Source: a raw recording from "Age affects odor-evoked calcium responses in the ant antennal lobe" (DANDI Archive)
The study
The authors image the antennal lobe of living clonal raider ants (Ooceraea biroi) during odour stimulation, to ask whether odour coding differs between young, nurse-like ants (about two weeks old) and older, forager-like ants (about two months old). Stimuli are five general odorants, two alarm pheromones or paraffin oil solvent; odours are at 3% or 48%.

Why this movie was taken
It is one recording of many in that collection, not chosen for what it shows. A 15-day-old worker (clonal line B; ie1-DsRed, ObirOrco-QF2, 15xQUAS-GCaMP6s) receives 3% isopropanol, a general odorant, triggered from 2.4 to 7.4 s. GCaMP6s reports calcium in Orco-positive olfactory sensory axons in the glomeruli. Two-photon, right lobe; up is lateral, right is anterior (the picture may be rotated or mirrored). Top row: mean of 4 planes 25-70 µm deep; bottom: 4 planes 85-130 µm. Left: fluorescence. Right: dF/F against the first 3 volumes (dark grey none, brighter a rise, black a fall). 40 volumes, 1.21 s apart, 0-47.18 s; 0.385 µm per pixel. Glomeruli outside these planes are missed. Planes are aligned in x and y only: depth shifts can give flicker or bright and dark mottling, and bleaching slow dimming.

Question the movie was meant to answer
Does calcium in the glomeruli change around the odour pulse, and if so where, when and for how long?

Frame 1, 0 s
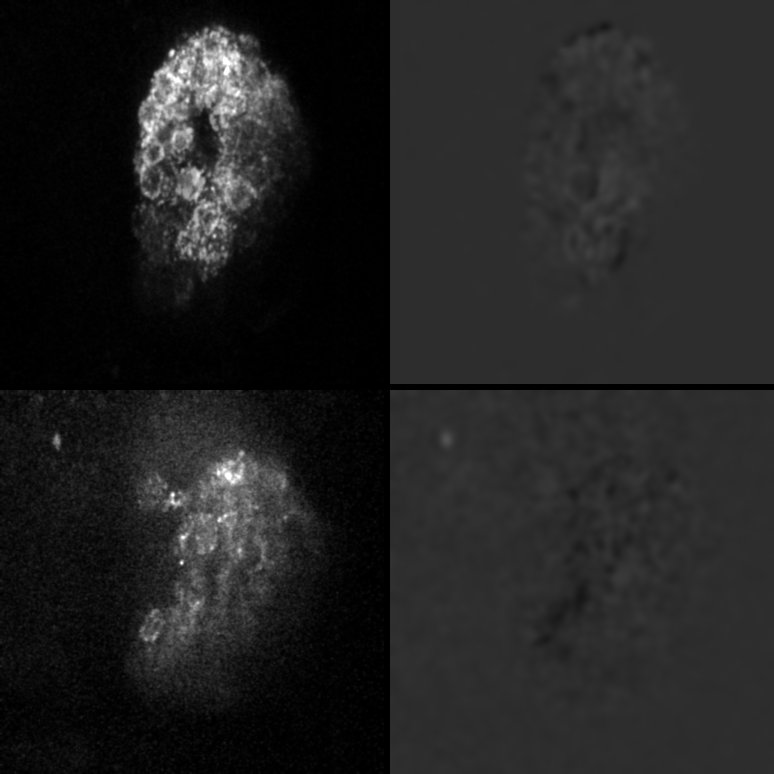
The olfactory sensory neurons of this young worker are in their pre-odour state, and their axon terminals in the right antennal lobe show resting calcium. Each such neuron typically expresses one odorant receptor together with the co-receptor Orco. Axons of neurons sharing a receptor converge on one glomerulus, where they synapse onto projection neurons and local interneurons; clonal raider ants have about 500 glomeruli. When an odorant opens the receptor-Orco channels on the antenna, spikes travel to these terminals and calcium enters, brightening GCaMP6s. A general odorant such as isopropanol, here at 3%, therefore tests which receptor channels are recruited.

In the superficial planes, glomeruli are packed around a dark core, probably axon-poor central neuropil or tracts. Several appear as bright rings, consistent with sensory terminals concentrating in the glomerular rind, as in other Hymenoptera. Deeper, the lobe is dimmer and blurrier, with a few outlined glomeruli and streaks that are probably axon bundles.

No glomerulus stands out in dF/F. This volume belongs to its own baseline, so near-zero values are expected and do not prove silence. The faint dark streak in the deeper lobe follows no glomerular outline and could be a small depth shift. The odour valve opens about 2.4 s from now.

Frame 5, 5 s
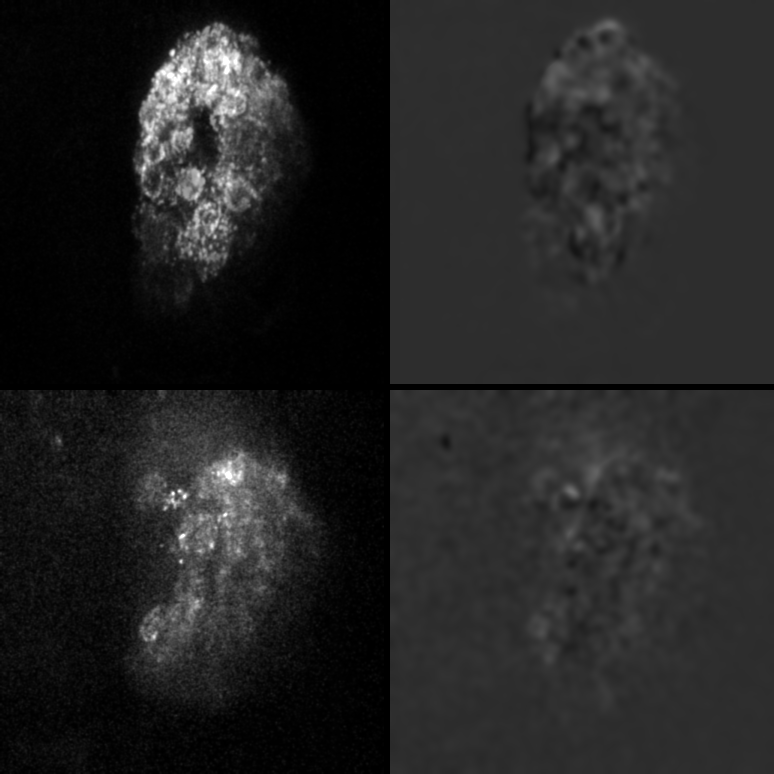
The first sign of a response reaches the sensory axons by the end of this interval, about 2.4 s after the valve was triggered. In the superficial planes, the lateral part of the lobe brightens smoothly across many glomeruli, from about 2% above baseline at 3.6 s to about 11% at 5 s, while the outlines of the glomeruli there and along the posterior edge hardly change. Axons of several receptor types are probably beginning to load their terminals with calcium as isopropanol arrives, although at this size the rise is not yet secure. The delay fits the odour line plus transduction and the indicator's own rise. The deep lobe is only a few per cent above baseline.

The brightest deep rise is different. It appears beside the deep posterior-lateral puncta in a single volume at about 3.6 s, as those puncta resolve differently, and then stays level. A step of that kind fits tissue shifted slightly in depth, perhaps by body muscles or haemolymph flow, better than firing axons.

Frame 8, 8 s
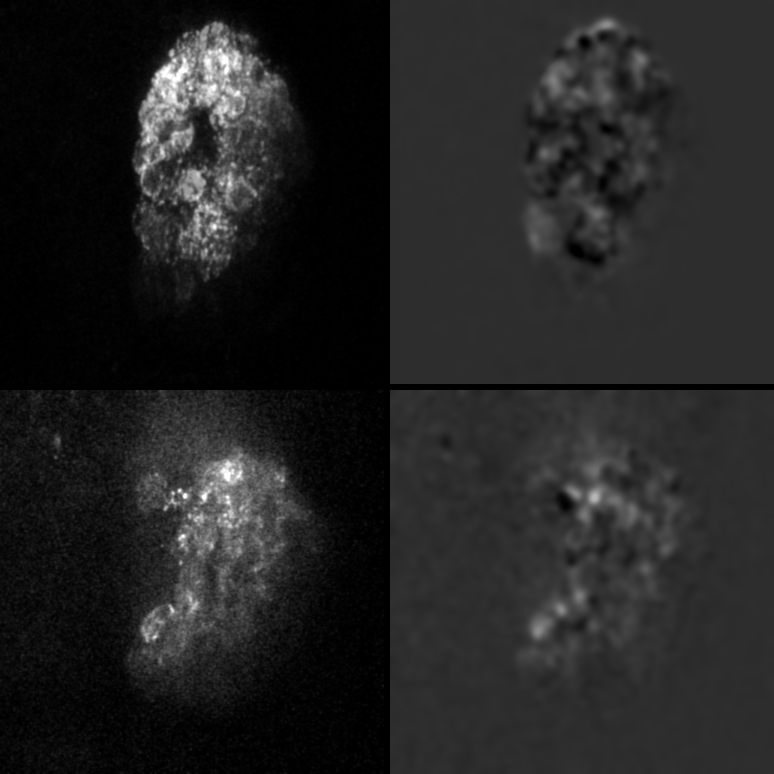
Sensory axons in the superficial lobe are now responding in at least two places, most likely to isopropanol. Across the lateral superficial glomeruli, fluorescence peaks about 22% above baseline at 6 s and has already fallen to about 12% by 8 s, so calcium entry there is brief and probably adapting. In the posterior-medial lobe, one dim, glomerulus-sized patch jumps from about 9% to 40% between 5 and 6 s, without the paired dark edge seen elsewhere, and reaches nearly 50% as the pulse ends. A second isopropanol recording from this ant repeats the lateral rise almost volume for volume, and the patch more weakly, which chance movement would not predict.

The deep lobe begins to follow. A lateral spot and the posterior-medial glomerulus climb through these volumes to about 20 to 30% above baseline, and both are still rising.

The brain also shifts slightly: superficial posterior rings merge into a band from about 6 to 7 s, and small rises and falls lie side by side around the core. That fine mottling is probably displacement, but it does not explain the smooth regional rises.

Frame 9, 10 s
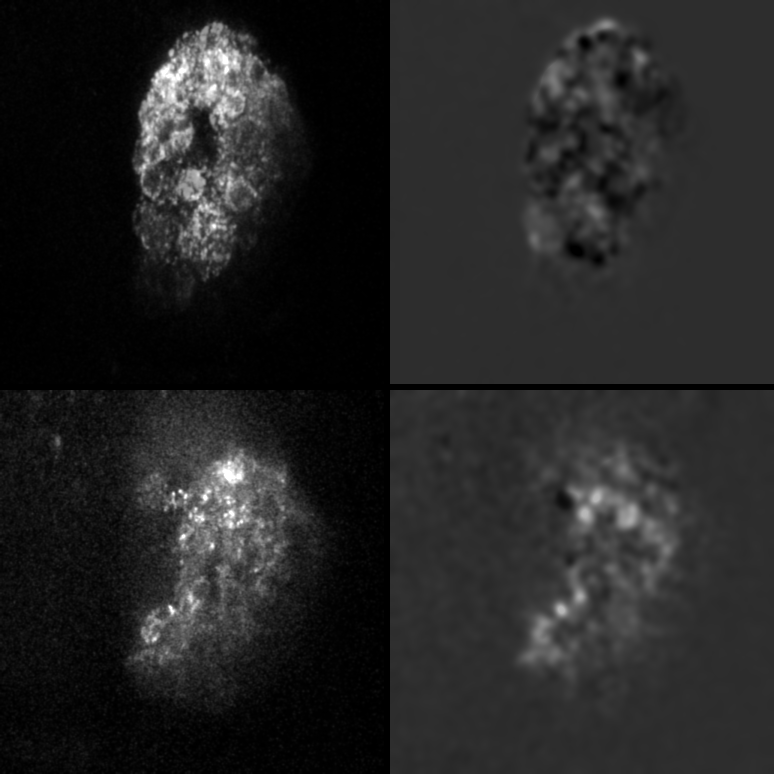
The deep sensory axons are now recruited strongly, about two seconds after the valve closed. In this single volume the mean deep rise roughly doubles, from about 12 to 22%, and the lateral spot goes from about 30 to 60% above baseline; the posterior-medial glomerulus, the streaks beside it and the anterior flank join in. The superficial glomeruli keep the same outlines across this step, so a movement of the whole lobe large enough to double the deep signal is unlikely. Odour held in the line or on the antenna, prolonged firing and the slow indicator could together make calcium peak after the valve closes. In Drosophila, sensory axons also show odour responses that outlast the stimulus (PMC5960692).

The superficial posterior-medial patch holds at almost 50%, so its axons have not yet begun to recover, while the lateral superficial rise stays near 11%. The posterior-medial ring changes shape slightly, and part of the sharp branching there may be a changed cross-section.

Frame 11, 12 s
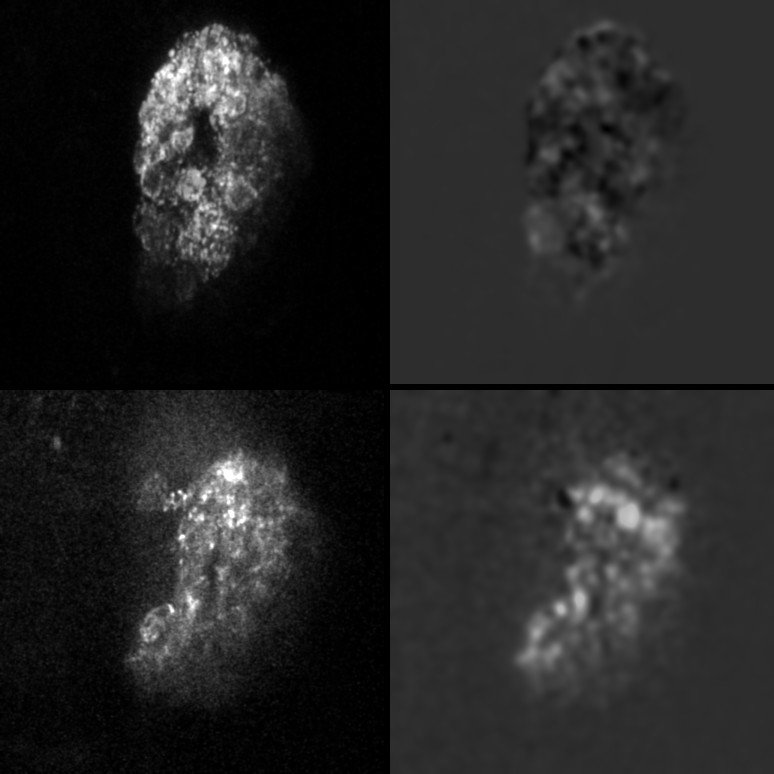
Calcium in the deep sensory axons reaches its maximum at about 12 s, nearly five seconds after the valve closed. The lateral spot has almost doubled its fluorescence, the anterior flank is nearly 60% and the posterior-medial region about 50% above baseline, and the deep lobe as a whole is up by about 30%. About two thirds of the deep lobe shows some rise, strongest along rims and axon-like streaks where terminals and fibres are dense. Recruitment this broad suggests that isopropanol drives many receptor types, or that residual odour keeps them driven. Another isopropanol recording from this ant peaks in the same volume and mostly in the same regions, which makes an odour-locked response the best reading.

The superficial lobe is already recovering. Its lateral rise has fallen to about 6%, while the posterior-medial patch remains some 40% above baseline. Different receptor neurons therefore seem to end their responses at different speeds, although the fall beside the deep lateral puncta and the superficial mottling show that small displacement persists.

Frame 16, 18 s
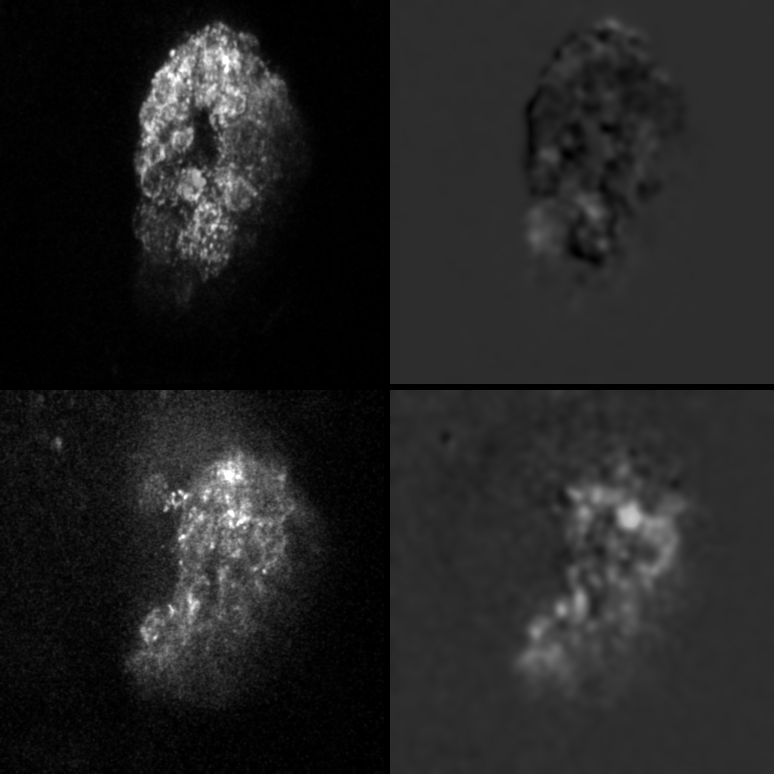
The deep sensory axons begin a slow recovery, with their response pattern nearly unchanged about 11 s after the valve closed. The mean deep rise falls from about 30 to 21%; the lateral spot is still more than 80% above baseline, the anterior flank settles into a curved, rim-like rise near 46%, and the posterior-medial rise weakens to about 38% and turns more diffuse. Decay this slow is longer than GCaMP6s alone should need, so residual odour, continued firing or slow calcium clearance is probably holding the terminals up.

The lateral superficial rise ends by about 15 s and then slips below baseline, probably through bleaching. The superficial posterior-medial patch lasts much longer, staying above 40% until 17 s and near 38% at 18 s.

In the last volume the superficial mottling smooths and the posterior-lateral rings regain their outlines, so the brain probably shifts partly back toward its baseline depth. The deep pattern and the patch both survive this return, which favours calcium over displacement as the source of most of their rise.

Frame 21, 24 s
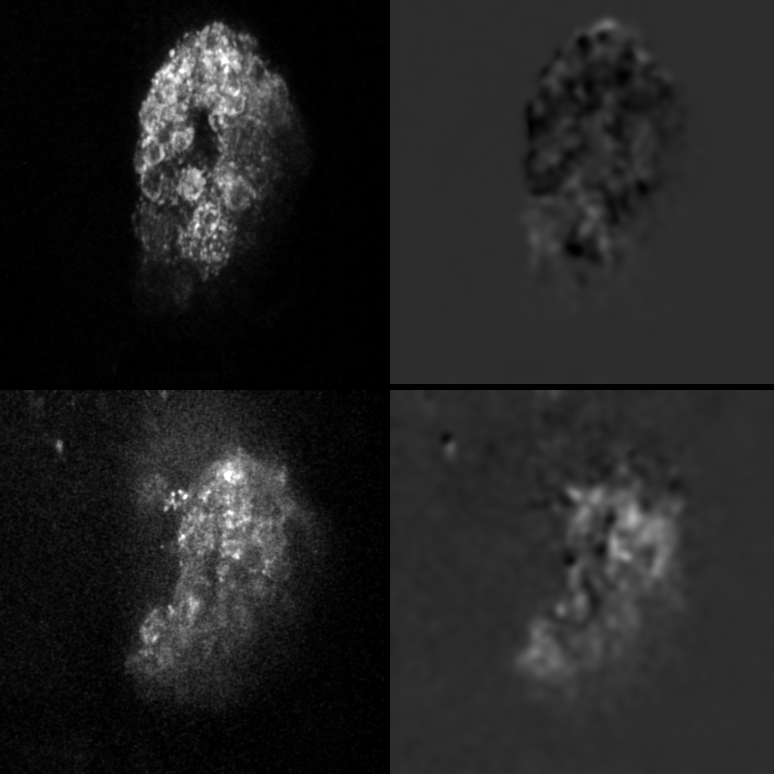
The sensory axons continue to recover slowly from the odour, 11 to 17 s after the valve closed. The mean deep rise eases from about 21 to 17%, the bright lateral spot from more than 80 to about 55%, and the superficial posterior-medial patch from about 38 to 29%. Each declines gradually and without a new peak, as expected if firing is ending and terminals are clearing calcium.

One change is too abrupt for that. At about 19 s a spot next to the bright lateral one appears within a single volume, joining it in a curved outline that then persists, as fresh puncta come into view. A small depth shift has probably brought a neighbouring rim of active terminals into the planes; sudden firing in one receptor type is possible but would be less likely to coincide with new structure.

The superficial lobe falls further below baseline, unevenly, and its posterior rings blur around 21 s and sharpen again by 24 s. Movement and bleaching therefore ride on top of the decaying response rather than replacing it.

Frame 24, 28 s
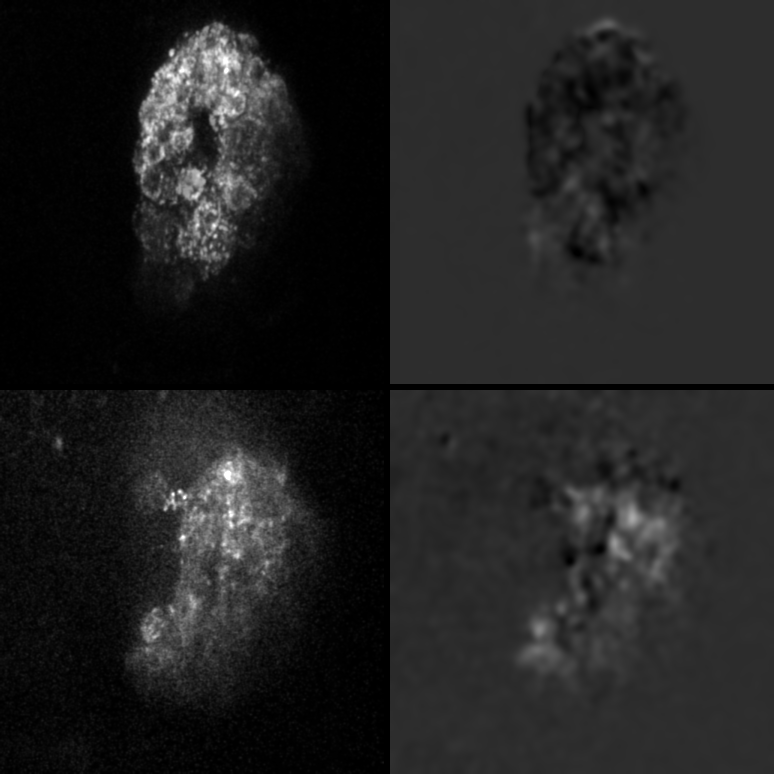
The sensory axons keep returning toward rest, 17 to 21 s after the valve closed, and no new odour response begins. The mean deep rise falls from about 17 to 9%, the anterior flank from about 40 to 29%, and the superficial posterior-medial patch halves to about 15%. The deep lateral curve keeps its layout as it dims, so the same terminals are recovering together.

A compact spot in the deep posterior-medial lobe behaves differently. Elevated since the odour, it brightens again by 25 s, peaks near 27 s and then eases, while its glomerulus changes from a broad, open ring to a smaller, more filled one. Its terminals are probably being cut at another level, although brief spontaneous firing in one receptor type could look similar.

The superficial posterior rings blur at 25 s and return clearly by 28 s, when the superficial mottling is at its lowest for this stretch. Part of the deep drop in that last volume may therefore come from the brain shifting back. Superficial glomeruli otherwise stay below baseline, consistent with bleaching.

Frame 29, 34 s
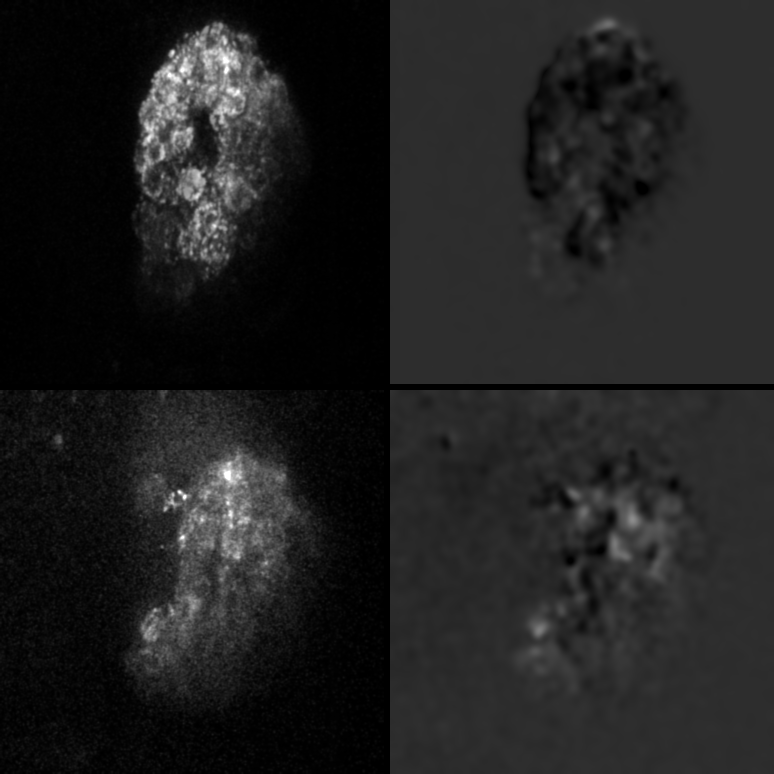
The last part of the odour response is fading from the sensory axons, 21 to 27 s after the valve closed. After a brief partial rebound at 29 s, the mean deep rise drops to about 2%; the lateral curve weakens while keeping its layout, with its bright spot still about 35% and the anterior flank about 14% above baseline. The superficial posterior-medial patch reaches baseline by 34 s. It has thus outlasted the odour pulse by more than 20 s, far longer than the lateral superficial glomeruli, probably because its neurons stop firing or clear calcium more slowly.

The deep posterior-medial rise shrinks to a compact spot, bright again at 29 s. That renewed brightening fits small changes in how the glomerulus is cut, and its ring changes shape again, although spontaneous firing of its axons remains possible.

The superficial lobe stays below baseline. Its mottling sharpens from 29 to 31 s and softens by 34 s as some posterior rings regain their outlines, so small depth shifts continue. Dimming that crosses many glomeruli probably reflects bleaching, though lower resting calcium cannot be excluded.

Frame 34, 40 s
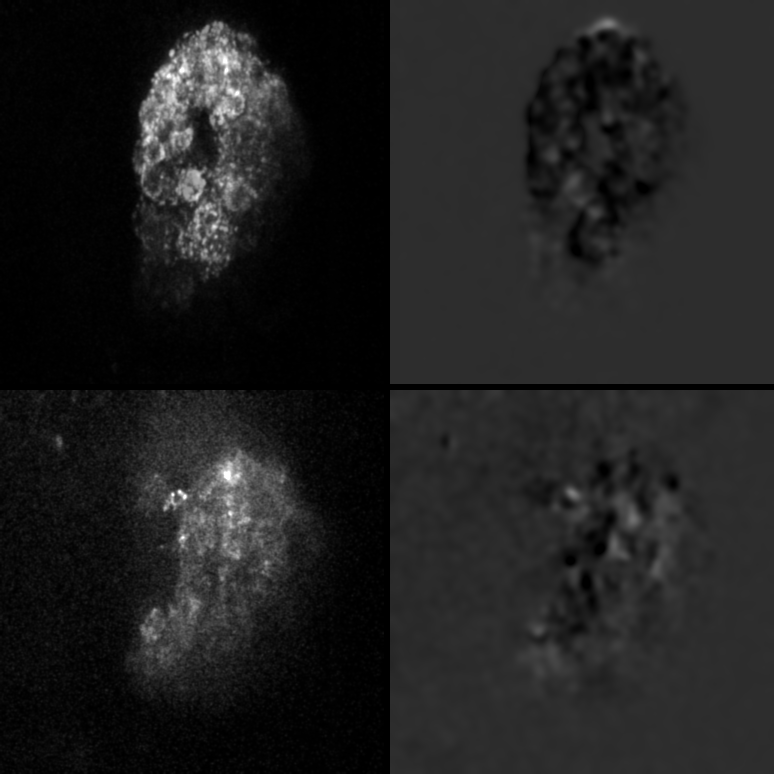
Only a small residue of the response remains in the deep sensory axons 27 to 33 s after the valve closed. The lateral spot declines from about 35 to 22% above baseline and the anterior flank from about 14 to 9%, keeping their layout, while the mean deep signal slips just below zero. The most active terminals are therefore the last to recover. The deep posterior-medial spot nearly disappears as its glomerulus becomes less sharply outlined.

Movement is now the larger source of change. Superficial falls sharpen around 35 to 36 s, especially at the posterior-medial end, as posterior rings blur and parts of the deep lobe brighten slightly; the rings blur again at 39 s and recover at 40 s, when the mottling softens. Beside the deep posterior-lateral puncta, a compact rise with an adjoining fall sharpens as the puncta take on a more ring-like arrangement. That rise has not decayed with the rest, which marks it as displacement rather than calcium. Slow bleaching probably adds to the net dimming, although lower resting calcium cannot be excluded.

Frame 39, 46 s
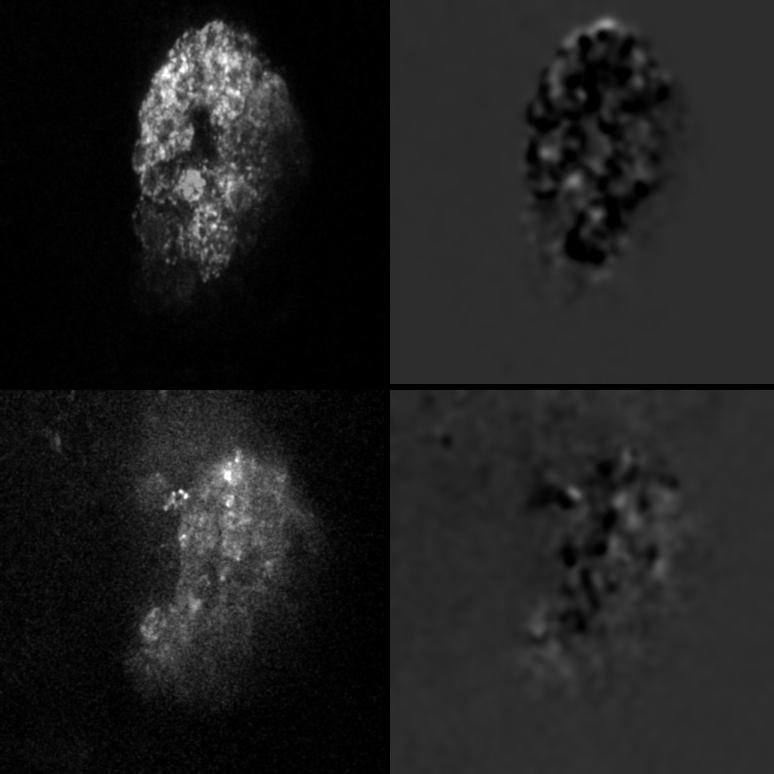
The sensory axons are close to rest 33 to 39 s after the valve closed. Of the odour response, only the deep lateral spot, at about 13 to 20% above baseline, and a trace along the anterior flank remain; the superficial posterior-medial patch stays at or slightly below baseline.

The brain keeps moving in depth, now back and forth. Superficial posterior glomeruli lose their ring outlines at 42 s, partly regain them by 44 s and lose them again at 46 s, when they match their starting appearance least of all. The mottling is strongest when the rings blur, so most of it probably comes from how glomeruli are cut rather than from calcium. Body-muscle contractions or gut movements could drive this. In the deep lobe, the rise beside the posterior-lateral puncta peaks near 42 s, then shrinks as its adjoining fall widens.

This stretch is a useful internal comparison: displacement is greatest here, yet the broad deep rise is almost gone. Displacement alone therefore does not account for that earlier rise.

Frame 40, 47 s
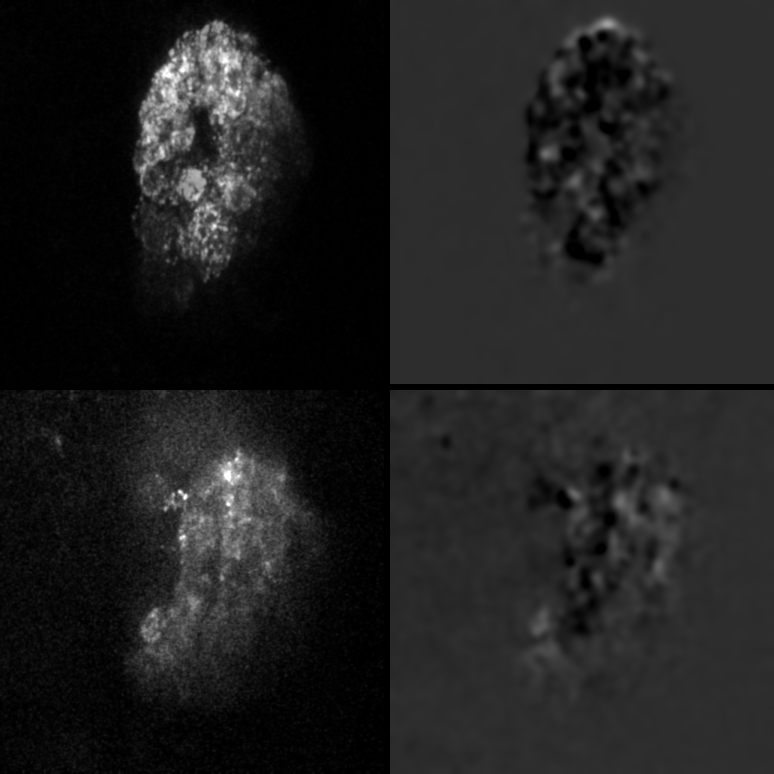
The sensory axons end the recording near their resting state, nearly 40 s after the valve closed, with only the deep lateral spot still some 17% and the anterior flank about 9% above baseline. Superficial posterior glomeruli partly regain their ring outlines in this last volume and the mottling there softens, another small reversal of the brain's movement. The strong fall at the posterior-medial end barely eases, so that tissue has probably not returned to its original depth, with some bleaching on top. Deep rises along the anterior flank and in the posterior-medial glomerulus strengthen by a few per cent as a ring there clears, which a changed cross-section explains more simply than renewed firing.

Overall, the lobe went through one response cycle: a brief lateral superficial rise at 5 to 8 s, a longer-lasting superficial posterior-medial patch, and a broad deep rise that peaked near 12 s and faded over some 20 to 30 s. Isopropanol is the likely cause, but without a solvent trial in this ant, airflow or another shared component of the puff cannot be ruled out.

